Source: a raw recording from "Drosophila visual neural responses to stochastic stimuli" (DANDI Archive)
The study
The authors image neurons of the motion-detection circuit in the optic lobe of living fruit flies by two-photon microscopy during visual stimulation. They alter ion channel expression in single cell types to ask how the timing of excitatory and inhibitory inputs to the direction-selective T4 and T5 cells sets the speed tuning of motion detection.

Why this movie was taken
It is one of many recordings collected to measure visual responses of single cell types with and without manipulation. This is a control female (Mi4_GC6f, no manipulation listed). Mi4 neurons, inhibitory medulla inputs to T4, express GCaMP6f (brighter when calcium rises; 930 nm excitation). One greyscale fluorescence panel; fixed contrast, gamma 0.9, 1 px smoothing, enlarged 2x. The clip is a 59.69 s excerpt (195 frames, raw frames 7603-8382 of 11577), 4 raw frames averaged per frame, about 0.31 s apart if the stated 13 Hz is right (a header says 3 Hz, taken as an error). Averaging hides faster changes. Frames appear already motion-corrected; bleaching is uncorrected. Stimulus type and times are not stored; stripes or uniform flicker are probably stray stimulus light. No scale; orientation may be rotated or mirrored; structures are not labelled.

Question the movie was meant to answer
Does fluorescence in the Mi4 neurons change over the minute during the visual-stimulus session, and if so where, when and how uniformly?

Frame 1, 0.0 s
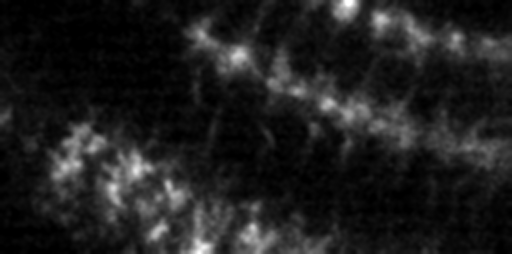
Mi4 neurons are columnar cells of the fly medulla, repeated once for each point in visual space. From other work, they are GABAergic, depolarize to local brightening (ON) with a relatively slow, sustained response, and release onto T4 dendrites in the deepest medulla layer, M10. There this delayed inhibition arrives on the null side of the T4 receptive field, while Mi1 and Tm3 supply excitation near its centre, so the time course of Mi4 helps set which speeds T4 prefers. GCaMP6f reports the calcium that follows depolarization in these arbors, and the experiment asks how that calcium follows the visual stimulus in an unmanipulated fly.

The Mi4 arbors occupy separate layers: two narrow, beaded bands and one broader zone of coarse clumps, probably successive columns cut side by side. Thin neurites cross the dark gaps between them, as expected of one cell type spanning several layers. The clumped zone may be the proximal M8–M10 arbors and the bands more distal ones, but orientation is unknown.

All three layers are already fluorescent, with some varicosities much brighter than their neighbours. One frame cannot separate active calcium from resting signal, indicator amount or focal depth, so this is only a reference state; activity must show as change over time.

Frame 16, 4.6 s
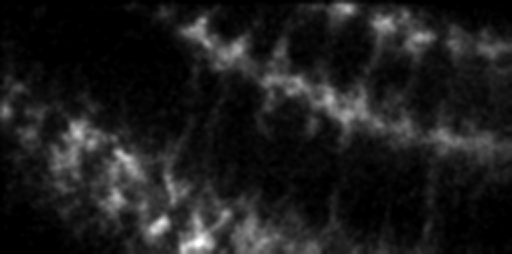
Mi4 arbors in the two narrow layers brighten modestly and together, then return to their starting level, a small shared rise that calcium entry could produce. Both bands gain about 15% by 1.5–3.4 s with their varicosities in place, while the clumps stay within about 10% of their first level; by 4.0 s the gain is gone. One column near the far end stands out: its varicosity in the outermost band gains about 40% by 2.5 s, together with fine branches in the middle band opposite.

At 4.6 s something else happens. The clumps in the broad zone have changed shape, several beads in the middle band have lost their outlines, and fine neurites have appeared in the gaps, one running almost continuously from near the middle band into the clumps. Calcium can brighten an arbor but cannot redraw it within a second. More likely the brain moved in depth, perhaps from muscle or gut movement in the living fly, which in-plane correction cannot undo. Brightness at that moment is therefore weak evidence of activity, but the newly visible neurite supports the reading that columnar Mi4 processes link these layers.

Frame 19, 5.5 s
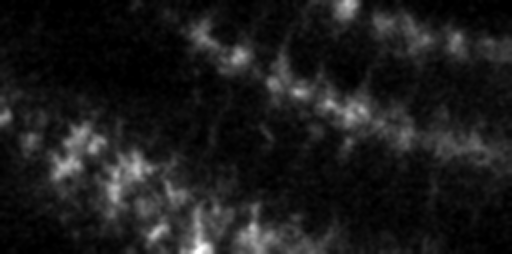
Mi4 arbors in both narrow layers begin to dim as the tissue settles from its excursion, the first hint that calcium is falling across many columns. By 4.9 s the clumps in the broad zone have taken on new shapes, the middle band separates into distinct beads again, and the long neurite running into the clumps largely drops out of view. From 4.9 to 5.5 s these arbors keep nearly the same form, yet the two bands lose a further 10–25%, while the clumps hold steady.

A fast switch followed by stability fits a brief displacement in depth that has relaxed. The dimming does not fit it as well, because it continues within fixed outlines, which is how a slow decline in Mi4 calcium should look. The varicosity at the edge of the outermost band has partly come back into view but stays about a quarter dimmer than at 3.7 s, before the excursion. Less than a second of decline is too short to name its cause; cells repolarizing after the earlier small rise, or slight residual defocus, could each explain it.

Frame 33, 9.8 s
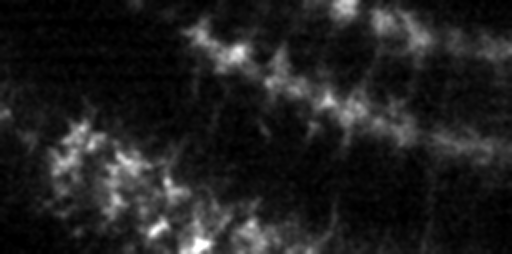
Mi4 arbors in the two narrow layers now show a clear shared fall and recovery, as calcium leaving and re-entering many columns would produce. Through 8.6 s the middle band drops to little over half its early peak, and the large varicosity at the edge of the outermost band loses about half its fluorescence. That varicosity then more than doubles by 9.2 s, and both bands regain most of their level by 9.8 s. The clumps follow in the same direction but only modestly, falling to about 88% of their usual level and then rising to about 112%.

The fairest comparison is 7.4 with 9.5 s, when the clumps have nearly the same outlines, so the focal plane is similar. The middle band is then about a third brighter with its beads in place, which refocusing alone explains poorly.

The recovery is staggered: beads near one end are bright by 9.2 s, while the far stretch is still dim then and only partly recovered at 9.8 s. Neighbouring columns view neighbouring points in space, so a stimulus reaching their receptive fields at different times could cause this order. One cycle without stimulus times cannot establish it.

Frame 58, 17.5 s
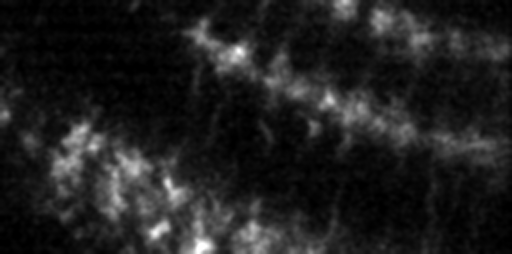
Mi4 arbors in both narrow layers stay at a raised level for several seconds, and within this a single column near the far end appears to switch on and off by itself. Its varicosity in the outermost band is faint until 11.4 s, roughly doubles in about 0.6 s, stays high until 14.2 s and fades by 17.5 s. Fine branches in the middle band opposite rise and fall with it, and a faint neurite joins the two. One Mi4 cell spans these layers, so higher calcium in that cell would light all of its parts together.

Movement in depth explains this poorly. The clumps have nearly the same outlines at 10.8 and 12.3 s, yet the column has doubled between them while the clumps have dimmed slightly. A brief excursion does redraw the clumps at 13.5–13.8 s, but the column was already bright before it.

The far stretch of the middle band also peaks near 14 s and then loses a third by 17.5 s, while the bead near the other end remains bright. Columns along the band are therefore probably active at different times. The bands together dip around 16 s and recover within a second.

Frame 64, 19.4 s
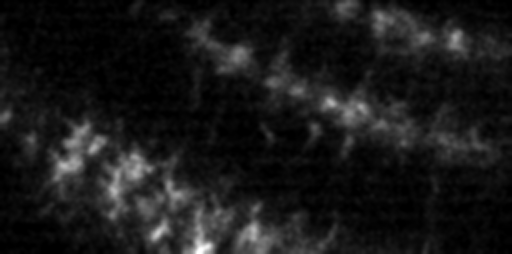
Mi4 arbors in the two narrow layers begin another shared fall, losing about a third of the middle band's fluorescence in 2 s, probably as calcium declines across many columns. The decline is staggered. The far stretch of the middle band is already dim at 17.5 s, whereas the bright bead near the other end holds until 17.8 s and then loses almost half by 19.4 s; beads midway along the band fade least. The large edge varicosity is down by nearly half. The clumps dim too, by about a fifth.

A brief depth excursion at 18.8–19.1 s redraws the clumps and shows a thin neurite linking the middle band to them. By 19.4 s the clumps have largely regained their shapes but the bands keep dimming, so the excursion does not explain the decline.

One column goes the other way. The outermost varicosity that stood out at 11.7–14.2 s brightens again from 18.8 s, with its fine branches in the middle band opposite, while its neighbours darken. A rise confined to one column spanning both layers fits calcium in a single Mi4 cell better than refocusing, and it shows that columns need not follow the population.

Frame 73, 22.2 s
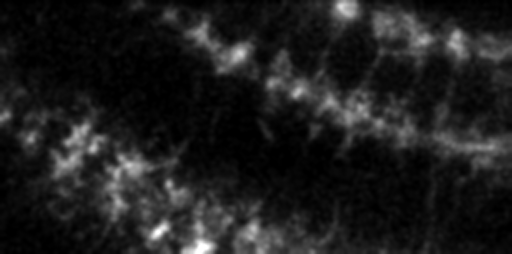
Mi4 arbors in both narrow layers reach the bottom of their shared fall and then rise fast, the strongest candidate so far for calcium entering many columns at once. Their varicosities fade through 21.2 s to about half their usual level, while the clumps dim much less. Between 21.5 and 22.2 s both bands nearly double with the clumps in similar outlines, and the large edge varicosity triples. The gaps stay mostly dark, so stray stimulus light cannot supply the gain.

Depolarization of many columns, perhaps by a widespread brightening, could produce this. The far stretch of the middle band is already bright at 21.8 s and the bead near the other end follows by 22.2 s, the reverse of the order at 9.2 s. A stimulus that reaches columns in varying order could do this, although a depth excursion at 21.8 s makes that first frame uncertain.

The single column near the far end stays bright until about 20 s while its neighbours dim, fades by 21.5 s, and then joins the common rise. The slow fall and quicker recovery resemble those of 5.5–9.2 s. Faint stripes, probably stray stimulus light, cross the gaps from about 16.6 to 21.5 s, as they did from about 6.8 to 11.7 s, so the screen may change state near these events.

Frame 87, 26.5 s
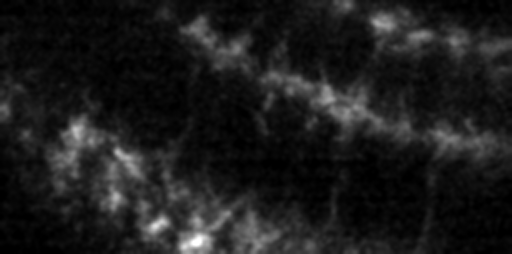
Mi4 arbors in the two narrow layers lose fluorescence again after the rise at 22.2 s, and the fall now shows at two separate depths, which makes calcium a stronger explanation. The coarse clumps switch between two recurring forms, one at 23.7, 24.3 and 25.8 s, the other at 22.8, 24.9 and 26.5 s. The tissue therefore seems to rock between two planes, probably through repeated body or brain movement.

Comparing like with like, both bands are dimmer at 25.8 than at 24.3 s, and dimmer at 26.5 than at 24.9 s. The outermost band and its large edge varicosity lose most, while the clumps dim less. A decline over 1–2 s would suit Mi4 cells repolarizing and clearing calcium, with GCaMP6f adding its own decay.

The match is imperfect: a slanting process appears among the clumps only at 26.5 s, so slight defocus may contribute. Without stimulus times, the cause of the decline stays unknown.

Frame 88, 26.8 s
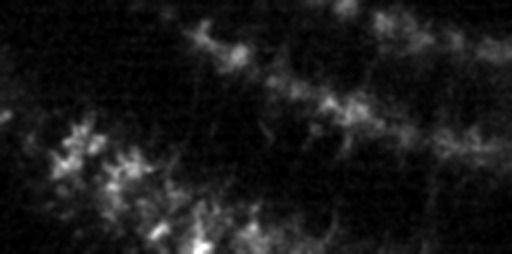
Mi4 arbors rock back to their more usual depth here, and nothing in this 0.3 s step by itself calls for a calcium change. In the broad zone, the diffuse clumps and the slanting process seen at 26.5 s give way to two compact, lobed clusters with a dark gap between them, while the long neurites crossing toward this zone fade. Neurites do not remodel this fast.

The bands change in mixed directions, as refocusing predicts: the bead near one end of the middle band and the large edge varicosity brighten somewhat, while most of the outermost band and much of the middle band dim. A shared depolarization should have raised most beads together.

The fair comparison is with 25.8 s, when the lobed clusters were also in view. Since then both bands have lost about another 10% and the edge varicosity somewhat more, with the clumps unchanged, so the decline in the bands continues. The two lobed clusters may be terminals of neighbouring columns, each bearing many small varicosities that would offer ample membrane for synapses.

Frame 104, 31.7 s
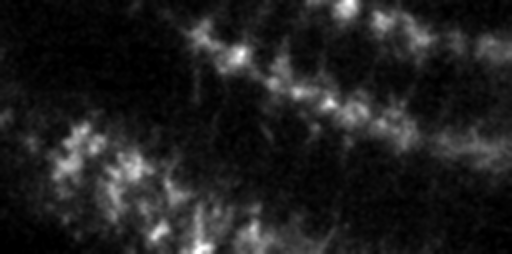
Mi4 arbors in the two narrow layers complete another slow fall and fast rise, the best evidence yet for a shared calcium change. From 26.8 to 30.2 s the middle band loses about 40%, with beads fading in place; it then more than doubles within about 1.5 s and ends above its starting level. The clumps move the same way but much less, losing about a tenth and then regaining roughly 30%. Brief depth excursions at 28.0 and 30.5 s interrupt the interval, yet 26.8 and 31.7 s show nearly the same clump outlines, so the net gain is not a change of plane.

Such a cycle would fit columns gradually losing calcium, then depolarizing together. Recovery is staggered again: the bead near one end of the middle band doubles by 30.8 s, the large edge varicosity follows at 31.1 s, and the far stretch by 31.7 s. A stimulus crossing neighbouring receptive fields could cause this order.

Three such rises have now come about 13 and 9 s apart. Faint stripes have crossed the gaps in three spells of about 5 s, starting near 6.8, 16.6 and 26.5 s, and each rise came late in a spell or just after it. Visual drive is therefore more likely, though what the screen showed is unknown.

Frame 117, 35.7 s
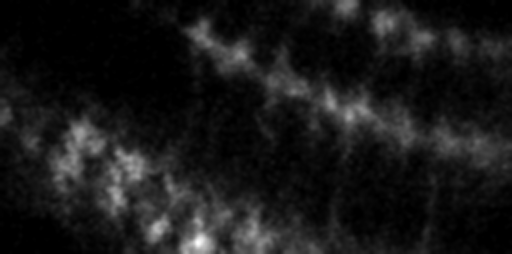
Mi4 arbors in the two narrow layers hold the level reached at 31.7 s for about 3 s, then fall together, which would suit a sustained calcium elevation ending as the cells repolarize. The tissue keeps rocking in depth, so only matching planes can be compared. When the two lobed clusters are sharp, the bands stay similar through 33.8 s but are dimmer at 35.1 s, including the bright bead near one end of the middle band. In the other plane, with neurites crossing between layers, both bands are much dimmer at 35.7 than at 34.5 s, while the clumps dim less.

The fall appears in both planes, which strengthens the calcium reading and repeats the decline at 24.3–26.5 s. The final match is imperfect, because the clumps at 35.7 s are in an intermediate form and blurred. The gaps darken slightly too, so less out-of-focus fluorescence or stray light could add a little. A stimulus ending, or turning dark, is a guess.

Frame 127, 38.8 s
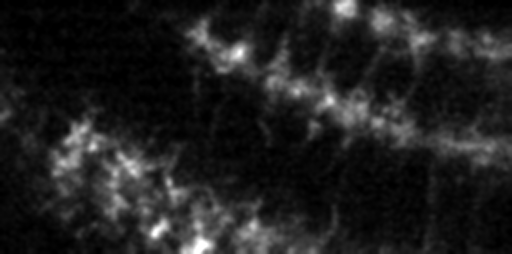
Mi4 arbors in the two narrow layers go through a fourth slow fall and fast rise, extending the decline that began near 35 s. In one recurring plane, with the lobed clusters in place, beads in both bands dim from 36.3 to 38.2 s, when the middle band is at about half its usual level. By 38.8 s, within about 0.6 s, it doubles and the large edge varicosity triples.

The fairest match for 38.8 s is 36.6 s. Both bands are more than half again as bright at 38.8 s, and the clumps with their slanting process gain too, by about 15% overall. The rise therefore reaches all three layers, most strongly in the bands, as depolarization of many columns together would produce. Some refocusing adds to it, since neurites linking the bands emerge. The smaller swing in the clumps may reflect compartmental differences or a higher resting signal.

The fall lasts seconds, longer than GCaMP6f itself usually needs to decay, so calcium itself probably declines slowly. Stray-light stripes have now begun a fourth spell, near 36.6 s, and their spells start every 10 s. The four large rises come 2–5 s after a spell begins, so they are loosely rather than strictly locked to it. This points to the stimulus without identifying it.

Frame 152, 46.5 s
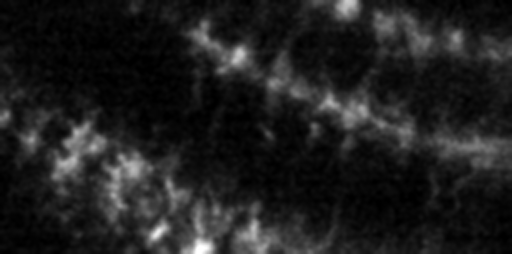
Mi4 arbors in the two narrow layers hold most of the level reached at 38.8 s for about 7 s, the longest elevation so far, then decline modestly, as if a sustained calcium elevation were slowly ending. At 40.0, 42.5 and 44.0 s, when the lobed clusters are sharp, the middle band differs little; by 46.5 s it and the outermost band are roughly a tenth to a fifth dimmer, while the clumps change less.

Within this plateau one column near the far end brightens by itself. Its varicosity in the outermost band is dim at 40.0–40.3 s, more than doubles by 41.8 s and fades gradually by 46.5 s, while its branches in the middle band opposite rise with it. The clumps keep nearly the same outlines at 40.0 and 41.8 s and dim slightly, so calcium in a single Mi4 cell is a better explanation than a change of plane. It is the column that behaved this way at 11.7–14.2 s.

Columns also differ as the decline begins: the far stretch of the middle band is still bright at 46.5 s. No second fast rise of the whole population is evident, and the bright slanting process in the clumps at 45.2 s comes with a depth excursion. This may be the start of a fifth decline.

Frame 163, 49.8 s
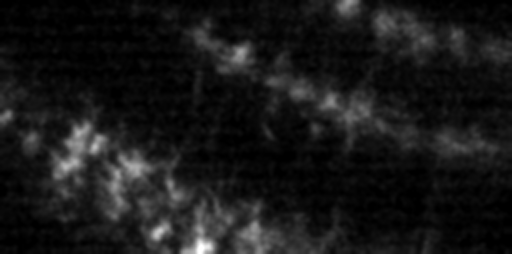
Mi4 arbors in the two narrow layers continue the decline suspected at 46.5 s, which now looks like a fifth slow fall, with no recovery yet. The fall passes through the columns in sequence. The large edge varicosity and the far stretch of the middle band have dropped by about a third by 47.4 s and 47.7 s, while the bright bead near the other end holds through 48.3 s. Between 48.6 and 49.8 s that bead and most others along the band fade in place, and much of the outermost band fades too. Receptive fields that lose light at different times could produce this order.

A brief depth excursion at 47.1 s sharpens the clumps and neurites. Apart from it, the lobed clusters keep similar outlines at 46.5 and 49.8 s and lose only about a tenth, whereas the middle band loses over a third, so defocus alone explains this poorly. Calcium falling across many columns fits better, with a smaller fall in the clumps. The edge varicosity reaches its low first, near 48.3 s, and has regained only a little by 49.8 s.

Stray-light stripes have crossed the gaps since about 46.5 s, again 10 s after the previous spell began. They are far too faint to produce the difference between bands and clumps.

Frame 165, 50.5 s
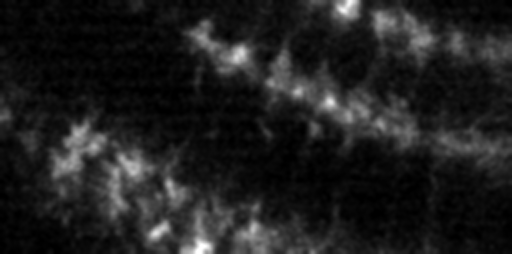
Mi4 arbors in all three layers recover quickly from the fifth decline, probably because many columns depolarize together and calcium re-enters. Beads along the middle band begin brightening by 50.2 s and are brighter still at 50.5 s, mostly in their former places, a gain of about two thirds; the outermost band matches it and the large edge varicosity doubles. The two lobed clusters keep nearly the same outlines and also brighten, by about a tenth, so the clumps follow the same event at a smaller amplitude. A change of plane or added stray light explains such graded, in-place gains poorly.

Some refocusing may still contribute: short processes emerge along the middle band toward the outermost one, and its far stretch gains new texture.

The slow fall and sub-second rise now recur a fifth time, about 12 s after the rise at 38.8 s and about 4 s after the latest spell of stray-light stripes began. Like the earlier ones, the rise falls within or just after such a spell, which strengthens the case for visual drive with variable timing. A brightening across many receptive fields is a plausible cause, but unproven. Why the clumps respond weakly remains open; compartment-specific calcium is one possibility.

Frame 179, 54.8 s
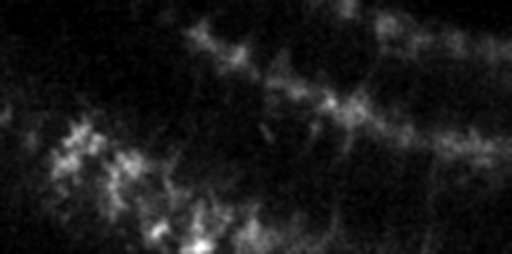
Mi4 arbors in the two narrow layers hold their fifth rise only briefly, then lose fluorescence again, as if the shared depolarization ended and calcium was cleared. The bands sag slightly at 51.1–51.4 s and partly recover by 52.3 s. During that recovery the column near the far end brightens strongly by itself: its varicosity in the outermost band roughly doubles by 52.0 s, together with its branches in the middle band, then fades within a second. Similar single-column rises came at 11.7 and 41.8 s, so this is probably calcium in one Mi4 cell, although neurites linking the bands also sharpen and refocusing may add to it.

Most of the common fall follows by 53.2 s. After a slight, uneven rebound at 54.2 s, the bands are dim again at 54.8 s. The lobed clusters have similar outlines at 50.5 and 54.8 s and lose only about 7%, against 30–50% in the bands, which argues against bleaching or less stray light as the main cause. The large edge varicosity loses most, while the far end of the middle band holds, so columns differ.

This elevation is much shorter than those after 31.7 and 38.8 s, so whatever drives the cells varies from cycle to cycle.

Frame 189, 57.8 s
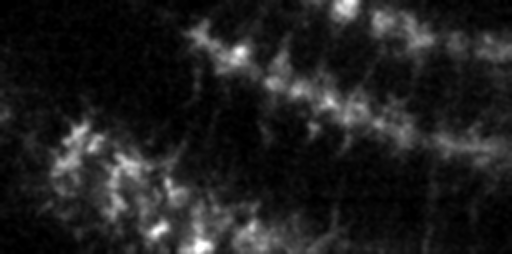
Mi4 arbors in the two narrow layers rise, sag and rise again within about 3 s, a faster alternation than earlier, probably from renewed depolarization of many columns plus some refocusing. A depth excursion at 55.1–55.4 s redraws both bands and the clumps, so its brightness is not a fair measure. By 55.7 s the lobed clusters have nearly regained their 54.8 s outlines at unchanged brightness, yet the large edge varicosity has more than doubled and both bands are brighter, which favours calcium entry. They hold to 56.6 s and sag by 57.2 s.

By 57.8 s, within 0.6 s, the edge varicosity and the beads near one end of the middle band brighten in place by about half, while that band's far stretch gains about a fifth. The clumps rise too, by about 15%. Sharper clumps and emerging neurites show that the plane may have shifted slightly.

A further spell of stray-light stripes begins near 56.3 s, again 10 s after the last. The rise at 57.8 s follows it, but the one at 55.7 s precedes it, the first clear rise outside a spell. Activity is thus only loosely tied to this alternation. The bands are dim at 57.2 s while the stripes are strong, so stray light does not create their brightness.

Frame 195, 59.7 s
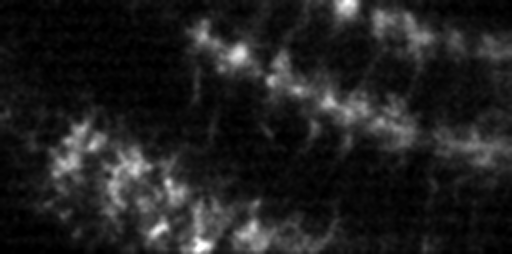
Mi4 arbors in the two narrow layers keep roughly the level reached at 57.8 s, so the latest apparent calcium rise shows no clear fall before the clip ends. Another depth excursion interrupts it: at 58.2–58.5 s the lobed clusters give way to a bright slanting process and compact spots, and a neurite briefly runs almost continuously from the middle band to the clumps, again supporting a columnar link between layers.

The clusters largely regain their outlines by 59.1 s. At 59.4–59.7 s the large edge varicosity and the bright bead near one end of the middle band are about as bright as before, with only small, mixed changes elsewhere; the single column near the far end stays dim, out of step with them. Faint stripes persist in the gaps with the bands now bright, so the stripes track the screen and not the brightness of the arbors.

Over the minute, the narrow layers fade and recover repeatedly, and the clumps follow at about a third of the amplitude. Depth excursions come and go without a consistent change in the bands, so shared calcium activity is the better explanation of most of the swings. The falls and rises keep loosely to a 10 s alternation in the stray light, which makes visual drive likely, though not proven.

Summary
Mi4 neurons repeat column by column across the medulla. From other work, they are GABAergic (PMC5435463), contact T4 dendrites mainly on the null side, and respond with slow, low-pass dynamics (PMC5582866), which suits them to shape speed tuning. Here their arbors form two narrow beaded layers and a broader clumped zone, linked by thin neurites.

The narrow layers rise slightly by 1.5–3.4 s, then repeatedly fade over seconds and recover faster, with lows near 8.6, 21.2, 30.2, 38.2 and 49.8 s and rises by 9.2, 22.2, 31.7, 38.8 and 50.5 s. Their fluorescence swings about twofold. Elevations lasted several seconds after 9.2, 31.7 and 38.8 s but were briefer after 50.5 s; a further low at 54.8 s led to rises at 55.7 and 57.8 s. The clumps follow in the same direction at about a third of the amplitude. One column near the far end also brightens by itself, at 11.7–14.2, 19.4–20.0, 41.8–45 and 52.0 s, in both layers together. Shared and single-column calcium changes probably explain most of this.

The tissue also jumped briefly in depth, redrawing clumps and neurites faster than cells could remodel. The bright periods stay about equally bright throughout, so bleaching cannot explain the falls.

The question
Largely answered. Fluorescence does change, in all three layers but most strongly in the two narrow ones. It is not uniform: columns differ in timing by up to about 2 s, and one column often acts alone. The strongest evidence is the cycle from 26.8 to 31.7 s and the recovery from 49.8 to 50.5 s, when clump outlines match at start and end; 30.2 and 31.7 s show the contrast. Depth excursions, as at 4.6, 22.8 and 55.4 s, disturb single moments, but overall the clump shapes that mark depth predict only a small part (about 13%) of the band signal, so calcium is probable.

Stray-light stripes come and go in spells of about 5 s, starting at about 6.8, 16.6, 26.5, 36.6, 46.5 and 56.3 s. The five large rises fall within these spells or just after them, and about a quarter of the band signal varies at this 10 s period, more than expected by chance. Three other control recordings show signs of the same alternation; Mi4 fluorescence follows its period in two of them, with different timing, and not in the third. Visual drive is therefore likely, but what the screen showed is not stored and the lag varies.

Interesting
1. The narrow layers fluctuate about three times more than the clumps, in step with them. Calcium may be compartmentalized within Mi4, or the clumps may have higher resting signal. The difference is sure, its cause is not; another control fly also shows larger swings in the bands. Test: volumetric imaging of single Mi4 cells with a calcium-independent red marker, comparing ΔF/F by layer.

2. Falls take seconds, while rises often take under 1.5 s, and the order along the band varies: the near end leads at 9.2 and 30.8 s, perhaps the far end at 21.8 s. Light leaving and reaching receptive fields in varying order, with slow calcium clearance, could produce this. Moderate confidence. Test: deliver timed light steps and moving bars and repeat in darkness; voltage imaging would separate membrane potential from calcium clearance.

3. One column brightens and fades independently of its neighbours, in its outermost varicosity, its middle-band branches and the neurite between them. This is probably one Mi4 cell seeing a local stimulus, or spontaneous activity in that cell; a local shift in depth is less likely, because its brightness does not follow the clumps' shape. Depth excursions, by contrast, are not followed by any consistent change in the bands, so movement and activity look largely unrelated here. Test: map that column's receptive field with local flashes, with a red marker to track depth.

